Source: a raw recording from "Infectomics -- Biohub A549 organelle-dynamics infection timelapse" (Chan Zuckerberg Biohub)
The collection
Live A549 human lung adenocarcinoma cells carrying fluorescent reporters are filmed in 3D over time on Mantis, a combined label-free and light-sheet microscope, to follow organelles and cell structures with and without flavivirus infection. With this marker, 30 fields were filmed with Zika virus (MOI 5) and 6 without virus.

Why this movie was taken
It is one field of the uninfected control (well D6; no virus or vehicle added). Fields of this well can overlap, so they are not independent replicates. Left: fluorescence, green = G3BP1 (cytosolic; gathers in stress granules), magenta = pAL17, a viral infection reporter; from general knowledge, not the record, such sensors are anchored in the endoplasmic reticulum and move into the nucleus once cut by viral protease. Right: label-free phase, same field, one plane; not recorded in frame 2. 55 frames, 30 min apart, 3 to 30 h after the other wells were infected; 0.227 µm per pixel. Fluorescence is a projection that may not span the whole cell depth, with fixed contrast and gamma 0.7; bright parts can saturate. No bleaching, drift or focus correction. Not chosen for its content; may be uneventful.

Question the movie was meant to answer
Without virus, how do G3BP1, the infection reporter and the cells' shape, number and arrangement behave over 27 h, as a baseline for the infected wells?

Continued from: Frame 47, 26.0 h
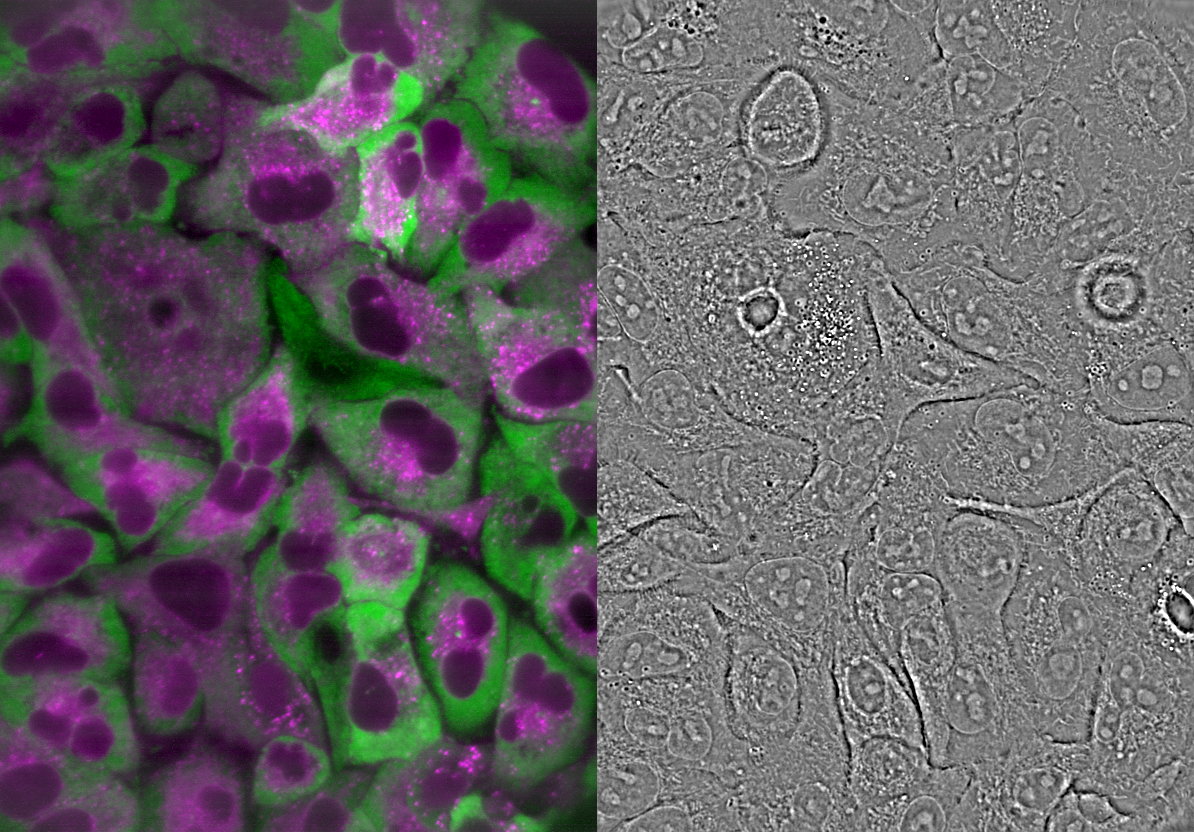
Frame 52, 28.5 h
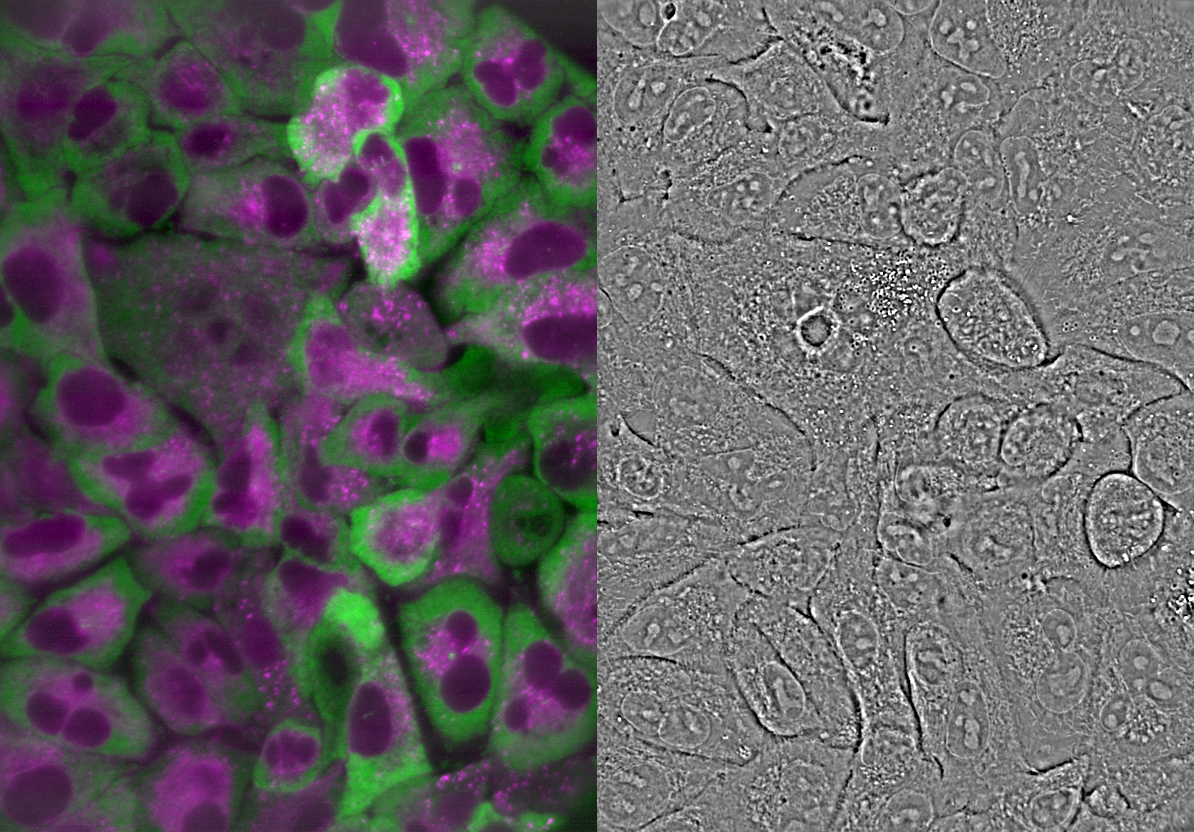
The mitotic wave continues, and it includes daughters of the early divisions returning to mitosis after one cell cycle. The central cell with pAL17 in its nuclear notch rounds up by 27.5 h and yields two nucleated daughters by 28.5 h, about 24 h after its own birth near 4.0 h. Its sister, with a two-lobed nucleus, has just rounded and lost its nuclear outline. A bean-nucleated cell above them, born at 5.0 h, is a sphere at 27.0 h and two blebbing daughters at 27.5 h. The notch is therefore not a reliable sign of coming mitosis: the central cell gained it only about 3 h before rounding, but the other two had carried theirs, with pAL17 in the hollow, through most of interphase. Membranes, probably Golgi or endosomes around the centrosome, may simply fill a hollow in the nucleus.

The upper-left sphere divides by 26.5 h, confirming metaphase. Cells at upper right and lower left split by 28.0 h, and a G3BP1-rich cell on the right is a sphere at 28.5 h. Rounded, out-of-focus bodies drift across in phase, probably detached cells or debris above the sheet.

The thin G3BP1-rich, pAL17-poor cell withdraws its tip from beside the multinucleate cell and spreads into the gap to its right. The lower bright G3BP1 daughter narrows as neighbours shift, bending its nucleus without breaking it down.

The multinucleate cell stays spread, although its central marker-free gap is less distinct. No stress granules are evident.

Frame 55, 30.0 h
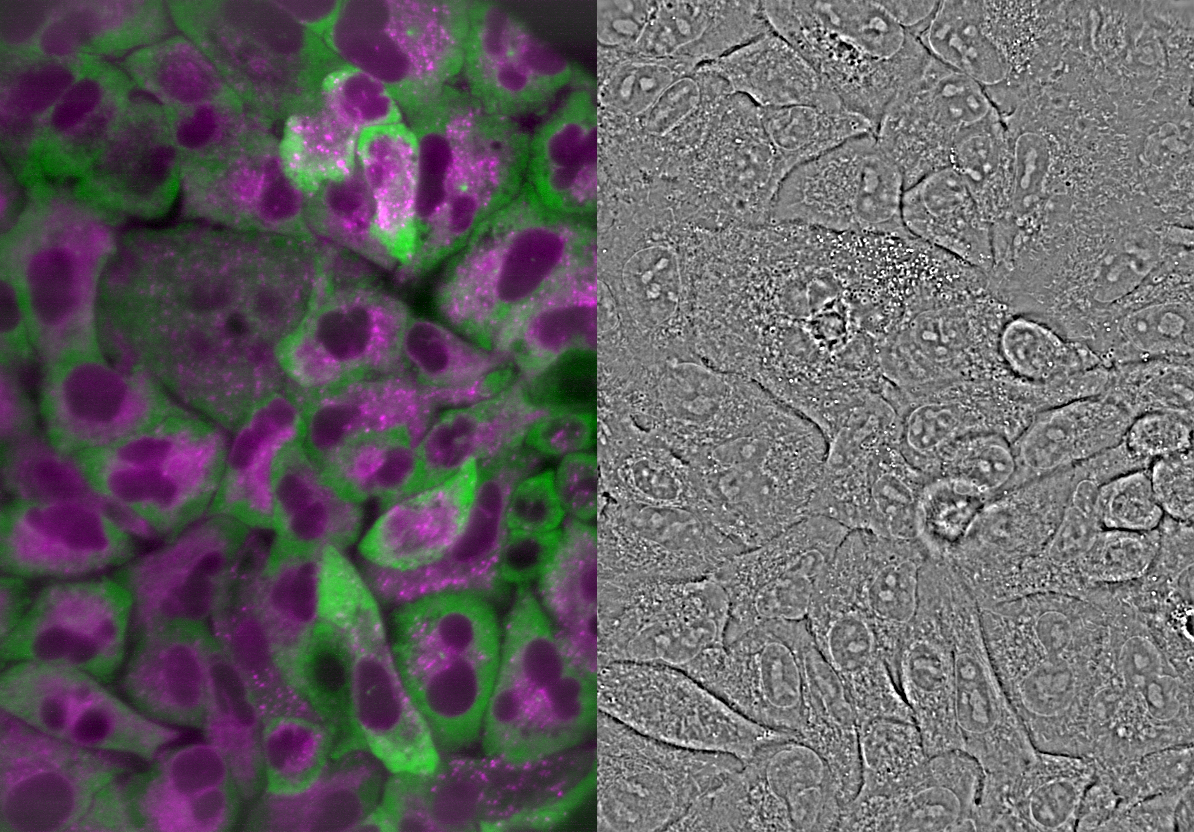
The sheet is still proliferating as the movie ends. The cell that had just rounded beside the multinucleate one gathers pAL17 into central clumps at 29.0 h and divides by 29.5 h. By 30.0 h one daughter is broad with a lobed nucleus, while its sister is smaller and thick-edged, probably only slower to respread. The G3BP1-rich sphere on the right yields two compact daughters by 29.5 h, and a right-edge neighbour rounds up, then becomes two bodies by 30.0 h.

The multinucleate cell stays spread and its marker-free gap is distinct again, so the fading at 28.5 h was temporary. It survives about 20 h after cytokinesis failed, and both markers are now much dimmer in it than before it divided, as expected if it has thinned.

The uninfected baseline is therefore frequent mitosis, increasing crowding and some nuclear abnormality, with G3BP1 diffuse apart from small foci beside some nuclei and no evident stress-granule response. pAL17 stays mainly perinuclear, but haze still overlaps a few nuclei, including in a G3BP1-rich central cell that becomes spindle-shaped and may overlie neighbours; that alone should not be scored as infection.

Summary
These A549 cells keep proliferating as an adherent sheet while G3BP1 stays dispersed in the cytoplasm and pAL17 marks a haze and perinuclear puncta, probably ER and other endomembranes. Cells round up, divide and respread within about 1–2 h throughout, but division comes in two waves: by eye, roughly 11 divisions at 3.5–10 h, 8 over the next 12 h and 14 at 23.5–30 h. Four cells born at 4.0–6.5 h divide again 18–25 h later, so the second wave is partly the first one returning after a cell cycle. During rounding cells lose their nuclear outline and pAL17 is displaced from the probable chromosome plate; daughters re-form nuclei that exclude G3BP1. Spreading and division close most of the open space by 12.5 h, and by 30 h the cells are crowded and often elongated.

One large pAL17-rich cell rounds into three lobes at 6.0 h, and three compact bodies appear by 6.5–7.0 h. They rejoin between 7.5 and 9.5 h, probably because cytokinesis failed. The resulting multinucleate cell flattens, dims in both markers as it spreads and survives to 30 h without another visible division. A binucleate upper-left cell probably repeats this: three bodies at 10.0 h, two of which share one outline by 11.0 h.

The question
The movie answers this in large part. G3BP1 remains diffuse, with no evident stress-granule response. Some interphase cells hold one or two small foci beside the nucleus; one was followed from about 11 h to 22.5 h, fading before that cell divided at 24.5 h. Counts of bright G3BP1 spots stay at about 4–20 per field here and in two other fields of this well, which may overlap, whereas in two Zika fields they rise from 7 to a peak of about 120–140. pAL17 haze overlaps some nuclei (12.5, 18.0, 30.0 h), but in the lower-left cell and its daughters it centres on granular cytoplasm beside a dimmer nucleus. Measured nuclear pAL17 is at most about 2.5 times its surroundings here; in the Zika fields it forms sharply bounded bright nuclei up to about 8 times. Cell number and crowding visibly rise. No cell in the sheet was seen to die, though rounded, out-of-focus bodies drift over it late on, probably detached cells or debris. Blebs, mitotic rounding and multinucleation are therefore background. pAL17's brightest signal falls by about 45% over the movie, and intensity steps near 8.5–9, 17.5 and 24 h occur in all five fields checked, so they are imaging effects. One well without automated cell counts cannot set rates or a threshold for infected wells.

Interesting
1. The three-lobed division reverses into a multinucleate cell (6.0–9.5 h), which then lasts about 20 h, and a second probable case follows (10.0–11.0 h). Extra centrosomes and arrest after failed cytokinesis could explain this; merging after multipolar division is reported in chrysotile-treated human cells (PMC4891019). I am fairly confident of the first failure, less of the second, and unsure of cause or arrest. Live H2B and centrin markers, then p21 staining or EdU, would test it.

2. A single G3BP1 focus sits in the nuclear hollow within the pAL17 cluster of some interphase cells. It lasts for hours and fades before division in the cell followed best. G3BP1 near the centrosome, or a small aggregate held there, could explain it. The focus is certain, its identity unknown. Centrin or pericentrin and a second stress-granule protein would test it. Notched nuclei with pAL17 in the hollow do not predict mitosis, since two cells carried them for about 20 h before dividing.

3. Several daughters respread with lobed or multiple nuclear profiles, from about 5.5 h to the end. Missegregation, uneven nuclear reassembly or light damage are possible. The shapes are clear, but the cause is unknown. H2B imaging at shorter intervals, compared with unilluminated cells fixed at the same time, would separate these.

